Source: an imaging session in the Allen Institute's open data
# Running dims PV interneurons on a blank screen and changes which motion drives them

When this mouse sprinted in front of an empty screen, the fast inhibitory cells of its upper visual cortex faded together. In four visual areas at once they lost about a third of their calcium signal, and they recovered when the animal stopped. Once moving dots filled the screen, the same behaviour had a different effect. Most cells in primary visual cortex now brightened during sprints, while many cells in the higher areas gained sensitivity to disorderly motion.

These cells are often treated as one uniform pool of inhibition. Here they largely agreed about the direction of motion, with most favouring front-to-back flow. They disagreed, strongly and stably, about whether motion should be orderly or noisy.

## The cells and the experiment

Parvalbumin (PV) interneurons fire rapidly and inhibit the cell bodies of nearby pyramidal neurons. They collect excitation from many of those same neurons, so their activity both reflects local excitation and restrains it. Other interneurons, notably somatostatin cells, inhibit them in turn.

The recording comes from one 69-minute session of the Allen Institute's OpenScope programme. The mouse, a four-month-old female, made the calcium indicator GCaMP6s in its PV cells. It was head-fixed, free to run, and had no task. A two-photon microscope imaged primary visual cortex (V1) and the anterolateral (AL), rostrolateral (RL) and anteromedial (AM) areas simultaneously. Each area was sampled at two depths, all between 115 and 258 µm, roughly layer 2/3.

There were 34 distinct, active cells: 6 in V1, 12 in AL, 10 in RL and 6 in AM. Fourteen also left a faint copy in the other plane of their area and are counted once.

The mouse first saw small grating patches that mapped receptive fields, then large gratings, then two minutes each of grey and black screen. Fifty minutes of bright dots moving on black followed, in 2,024 one-second trials half a second apart. Dots filled the screen, a small central disc, or both with different directions. Their coherence, the share of dots moving together, was 0, 60 or 100%. A "response" below is the rise in fluorescence during a trial, as a percentage of the cell's baseline. It rides on the fading signal of the previous trial, so differences are more reliable than ratios. Responses began within about 0.2 s, and wide-field dots excited 33 of the 34 cells.

## 1. On a blank screen, sprints dim nearly every cell

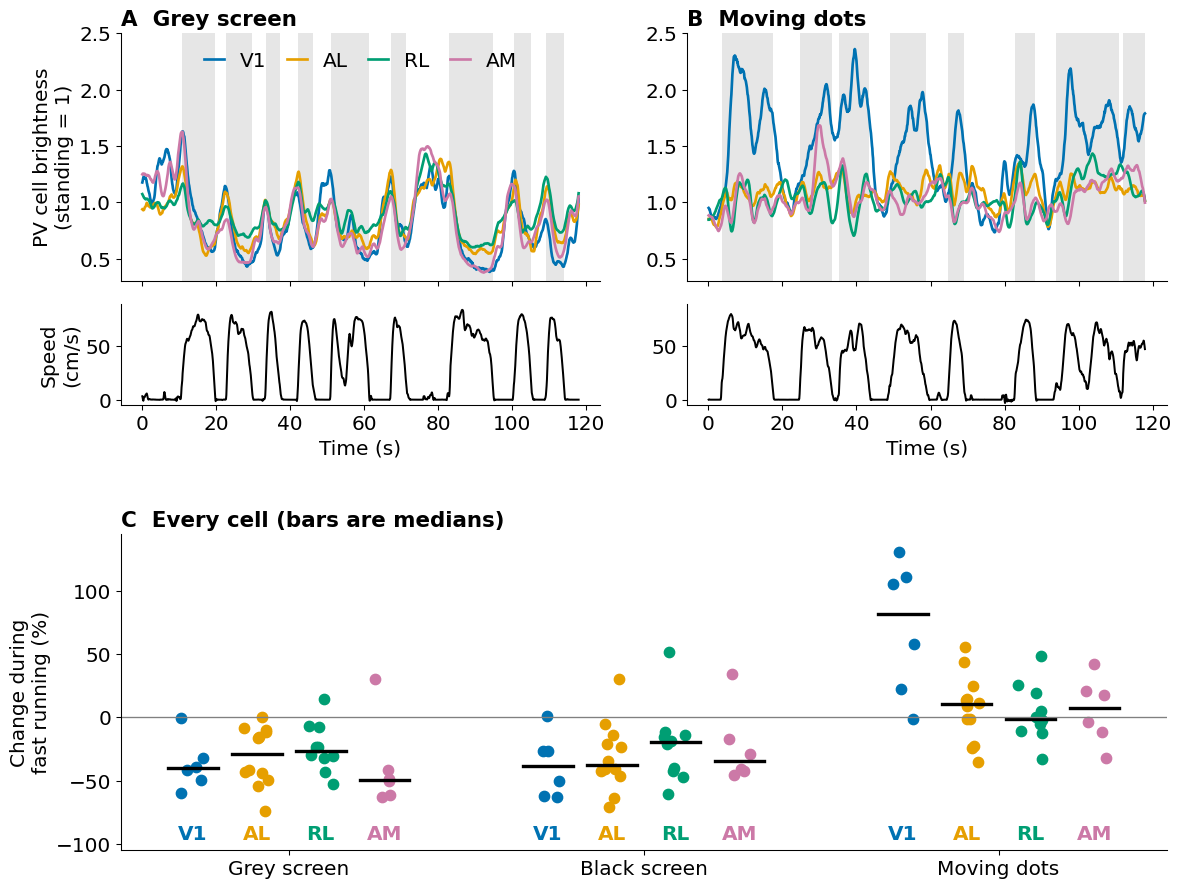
*Area averages on grey (A) and during dots (B), with running shaded. Panel C compares running above 30 cm/s with standing for each cell.*

On the grey screen, 31 of 34 cells were dimmer during fast running than during standing, 24 of them significantly. The median change was −36%. The black screen gave nearly the same result: 30 cells dimmer, 25 significantly, with a median of −32%. Every area took part.

The change had a consistent shape. Activity climbed during a pause, peaked about half a second into the next sprint at 114% of the standing level, and sank to 65% by three seconds. It fell in all 11 clean starts. Recovery took about three seconds after a stop. The indicator is slow, so firing probably changed faster than this.

Movement of the brain is an unlikely cause. Bright, inactive specks in the same images changed by less than 5% with running, and the dimming was present without any correction for background fluorescence. Extra light entering the eye is also a poor explanation, because the effect barely differed between grey and black. The pupil widened with running on both screens, however, so running and arousal cannot be separated. The pauses mostly lasted only seconds, so the cells could equally be described as activated by pauses between sprints.

Earlier studies disagree on the sign. Pakan and colleagues (2016, eLife) found that running activates most V1 PV cells, even in darkness. Dipoppa and colleagues (2018, Neuron) found that depth matters: on a grey screen, 36% of PV cells shallower than 300 µm were significantly suppressed, while deeper cells were more often excited. The shallow cells here fit the second account, with a larger fraction (71%), and extend it to three higher areas.

The mechanism is a guess. Running may recruit somatostatin cells that inhibit PV cells, or it may quieten the spontaneous excitation that PV cells pool. Neither idea easily explains the black screen: in the Dipoppa study, running in darkness slightly suppressed somatostatin cells and left pyramidal cells unchanged on average.

## 2. Moving dots cancel the dimming, and reverse it in V1

During a ten-minute stretch of dots with many sprints, the effect of running was more positive than on grey in 32 of 34 cells. In V1 the median change went from −40% to +82%, and five of six cells brightened significantly. The 28 higher-area cells had a median change of only +3%, with individual cells going both ways. A later stretch of running repeated the pattern, at +53% in V1 and −7% elsewhere.

The same cells thus changed in opposite directions at similar running speeds, which is further evidence against a mechanical artefact. Running is known to amplify visual responses in V1, including those of PV cells. Two influences probably add here: the widespread suppression seen on blank screens, and a gain on visual input that matters only when there is something to see.

The gain won most clearly in the three V1 cells whose receptive fields lay nearest the screen centre, which more than doubled in brightness. The other three changed by −1 to +59%, much like many higher-area cells. Nearly all higher-area fields lay further out, so the contrast could reflect position on the screen as well as cortical area. The strong reversal was also particular to dots: with large gratings, V1 rose by only 23%.

## 3. Four areas share a bias for front-to-back motion

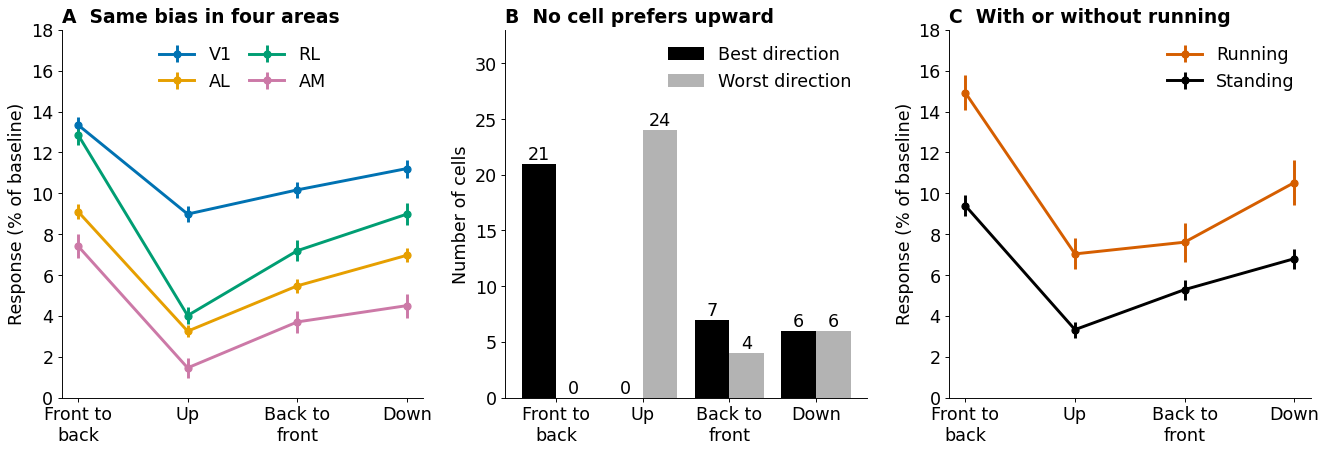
*Responses to the four cardinal directions of wide-field dots, named assuming the standard screen position facing the right eye. Error bars are standard errors across trials.*

Direction affected 33 of 34 cells more than shuffled trials would predict, and their preferences were far from evenly spread. Front-to-back motion, the flow a mouse sees to its side when moving forward, was the best of four directions for 21 cells. Upward motion was best for none and worst for 24. All 34 cells responded more to front-to-back than to upward dots. Mean responses were 10.7% for front-to-back, 7.9% for downward, 6.5% for back-to-front and 4.2% for upward motion, and all four areas ranked the directions in that order.

The bias did not need locomotion: front-to-back was best for 22 cells during standing and 23 during running. It was weaker but still present on trials with an almost motionless eye (18 cells). It was also stable. A tuned cell's preferred direction moved a median of 19° between the two halves of the dot presentation, against 46° when different cells were paired.

The tuning was nonetheless shallow, accounting for about 4% of a typical cell's trial-to-trial variance. Large gratings, shown only about ten times per direction, gave no front-to-back advantage, so the bias may depend on the pattern or its speed.

A preference for this direction is known in upper-layer neurons of V1 and RL, where it depends partly on direction-selective circuits in the retina (Rasmussen and colleagues, 2020, Nature Communications). Pooling probably explains why so many PV cells show it. A cell that sums many differently tuned neighbours averages away their individual preferences and keeps whatever bias they share. The surrounding mesh of PV processes carried the same bias, but the pyramidal inputs themselves were not seen.

## 4. Some cells prefer orderly motion and others prefer noise

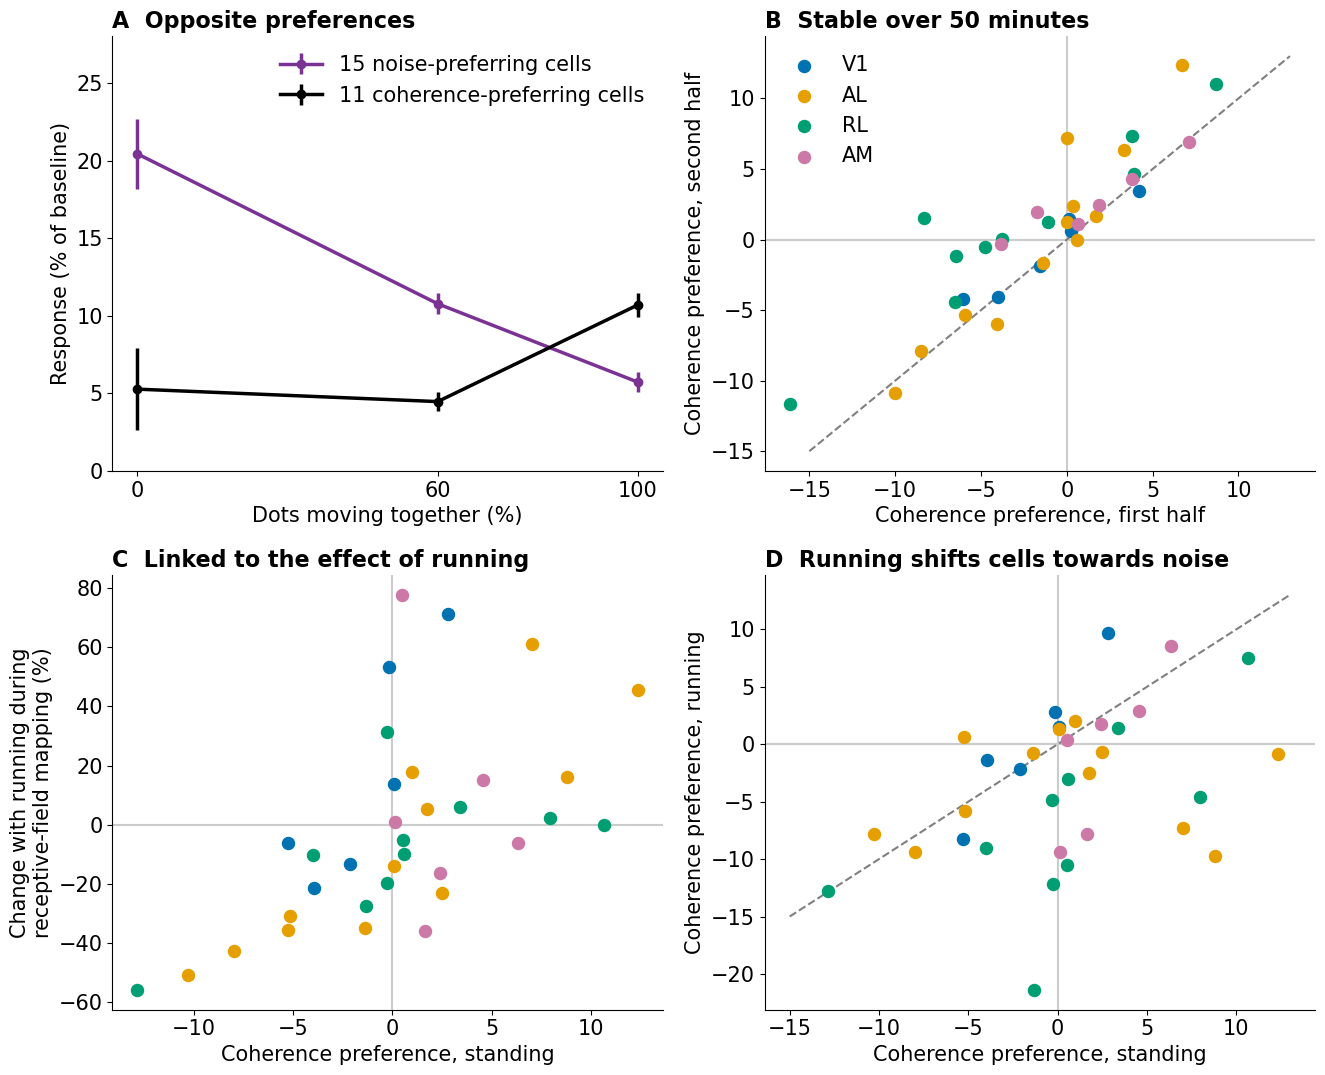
*Coherence preference is the response to 100% coherent dots minus the response to 60% coherent dots, in percentage points. Negative values mean a preference for noise. Each point in B to D is one cell.*

Averaged over all cells, uniform fields at 60% and 100% coherence both gave responses of 6.7%. That average concealed opposite effects. Eleven cells significantly preferred fully coherent motion and 15 preferred the noisier version; on standing trials alone the counts were 13 and 9. Both kinds occurred in every area, and the closest opposite pair in one plane lay about 50 µm apart. They form the ends of a continuum, with no evident gap between them.

The 44 trials of completely incoherent wide-field dots, which played no part in sorting the cells, confirmed the difference and raised the population average to about 11%. Noise-preferring cells responded with 5.7% at full coherence, 10.8% at 60% coherence and 20.4% at zero. Coherence-preferring cells gave 10.7%, 4.5% and 5.3%. Preferences correlated at 0.89 between the two halves of the dot presentation, and 24 of the 26 cells kept their sign. The local background showed a similar but weaker pattern, too small to account for the cells' signals.

A cell's preference also predicted how running affected it in a separate part of the session. During receptive-field mapping, running dimmed the noise-preferring cells by a median of 21% and brightened the coherence-preferring cells by 15%. Across all cells, the rank correlation between this running effect and coherence preference while standing was 0.63. The link held within V1, AL and more weakly RL, though not AM. It recurred with large gratings (0.53, or 0.33 allowing for slow drift), but was absent on the grey screen (−0.03) and weak during the dots themselves (0.22).

Noise-preferring cells tended to lie deeper, at a median of 212 µm against 141 µm, but two planes per area make this only suggestive. Sit and Goard (2020, Nature Communications) found stronger responses to coherent motion in cortex representing the lower visual field. These PV cells showed no such trend.

One plausible mechanism is a difference in inputs. Noise contains many directions at once, and perhaps more flicker, so it should suit a cell that pools broadly or whose inputs are suppressed by uniform surrounding motion. A cell fed by similarly tuned neurons should do better with coherent flow. PV cells are known to be most strongly connected with pyramidal cells that share their selectivity (Znamenskiy and colleagues, 2024, Neuron), so such differences are possible. Connections were not measured here.

## 5. Running tilts the higher areas towards noisy motion

Coherence preference was stable over time but depended on behaviour. While the mouse stood, higher-area cells responded about equally to 60% and 100% coherence, at 5.0% and 5.8%. When it ran faster than 20 cm/s, the response to noisy dots rose to 10.9%, while the response to coherent dots reached only 6.8%. Thirteen cells shifted significantly towards noise, all in higher areas and mostly in AL and RL. Two cells shifted the other way. V1 showed no shift towards noise.

The effect grew with speed. Mean coherence preference in the higher areas was +1.2 points at a slow walk, −3.0 at 10 to 20 cm/s and −5.3 above 45 cm/s. Most running came early in the session, but standing trials from that same period showed no shift. Nor did standing trials with a large pupil, although the pupil was larger still during running. The shift survived the exclusion of trials with large eye movements.

Running therefore did more than scale these cells' responses by a fixed factor. One guess is that it strengthens fast or broadly tuned inputs, which noisy dots drive well. If pyramidal cells do not gain equally, the extra inhibition could favour coherent flow during locomotion. That consequence is untested.

## 6. Some noise-preferring cells also respond to conflicting motion

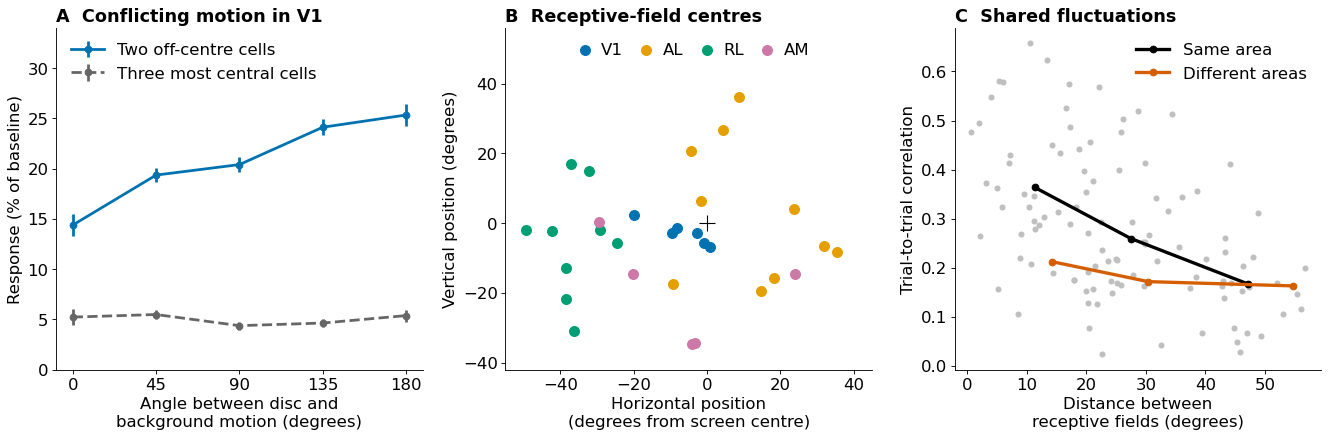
*A: V1 responses as the central disc's direction departs from the background's; at 0° there was no disc. B: receptive-field centres, with a cross at the screen centre. C: correlations between cell pairs; grey points are pairs within an area.*

Seven cells responded significantly more as the disc's direction diverged from the background's. The clearest cases were two V1 cells whose receptive fields lay 8° and 10° from the screen centre, perhaps near the disc's edge. Their mean response climbed from 14% for uniform motion to 19% at a 45° difference and 25% for opposite motion. The first step also adds the edge itself, but the later rise depends on direction alone. Three V1 cells with fields only a few degrees more central stayed near 5% throughout. No cell was significantly tuned to the disc's direction as such.

Six of the seven were noise-preferring cells. Across the population, sensitivity to conflict went with a preference for noise (rank correlation 0.53 in magnitude). Both stimuli put several directions in or near one receptive field, so broad pooling or release from same-direction suppression could explain both. Consistent with this, conflict mattered about three times as much with fully coherent dots as with dots that were already noisy.

This finding is less secure than the others. It was weaker in the second half of the dot presentation, and only about a third as strong during standing as during movement. The five cells outside V1 had receptive fields about 25 to 50° from the disc's centre, and a local mechanism does not explain the farthest.

## 7. Cells in one area fluctuate together when they watch the same place

PV cells had clear receptive fields: 33 of 34 were sensitive to patch position. Among the 30 with well-defined fields, the median width at half height was 26° in V1 and 41° in the higher areas, including the blur added by the patch itself.

With stimulus, running and pupil effects set aside, cells in one area correlated from trial to trial at 0.36 when their fields were within 20° of each other. Beyond 40° the correlation was 0.17, about the same as between different areas (0.16). It also fell with cortical distance, from 0.30 within 100 µm to 0.16 beyond 300 µm. Depth mattered little, at 0.26 within a plane and 0.24 across planes. Once receptive-field separation was taken into account, neither cortical distance nor similarity of coherence preference had a reliable further effect.

The likely arrangement is a weak signal common to all four areas, plus stronger input shared within an area by cells serving the same part of visual space. The common signal dominated on the grey screen, where cells in different areas were as correlated as cells in the same area (0.40 and 0.41). Running accounted for about half of that.

## 8. Long rests separate neighbouring cells in AM

Later in the dot presentation the mouse alternated between restless periods and five rests lasting up to a few minutes. Sixteen cells were significantly brighter during these rests than while standing in restless periods, and a few tended to be dimmer. The median difference was modest, at +15%, but three AM cells reached 1.9 to 2.8 times their restless level. Inactive specks in AM changed by less than 5%, which argues against a shift of focus. Standing still was evidently more than one state for these cells, and the narrower pupil during rests suggests lower arousal as the cause.

One AM cell opposed its neighbours throughout. It was 29% dimmer in long rests, and running brightened it by 30 to 42% on grey, on black and during dots. It was also the only cell suppressed by wide-field dots, by about 6% in both halves of the presentation, even though small patches excited it. It may receive unusually strong arousal-related input and surround inhibition. A single cell cannot establish a subtype.

## What this session suggests

In this mouse, upper-layer PV cells had two things in common across areas: lower activity during sprints on a blank screen, and a bias for front-to-back dot motion. They differed in how they weighed orderly against noisy motion, and running changed that weighting in the higher areas. A population average while the animal stood would have shown almost no difference between 60% and 100% coherence. These results come from 34 sparsely labelled cells in one animal, and calcium is an indirect measure of firing. How the pyramidal cells receiving this inhibition behaved was not recorded.

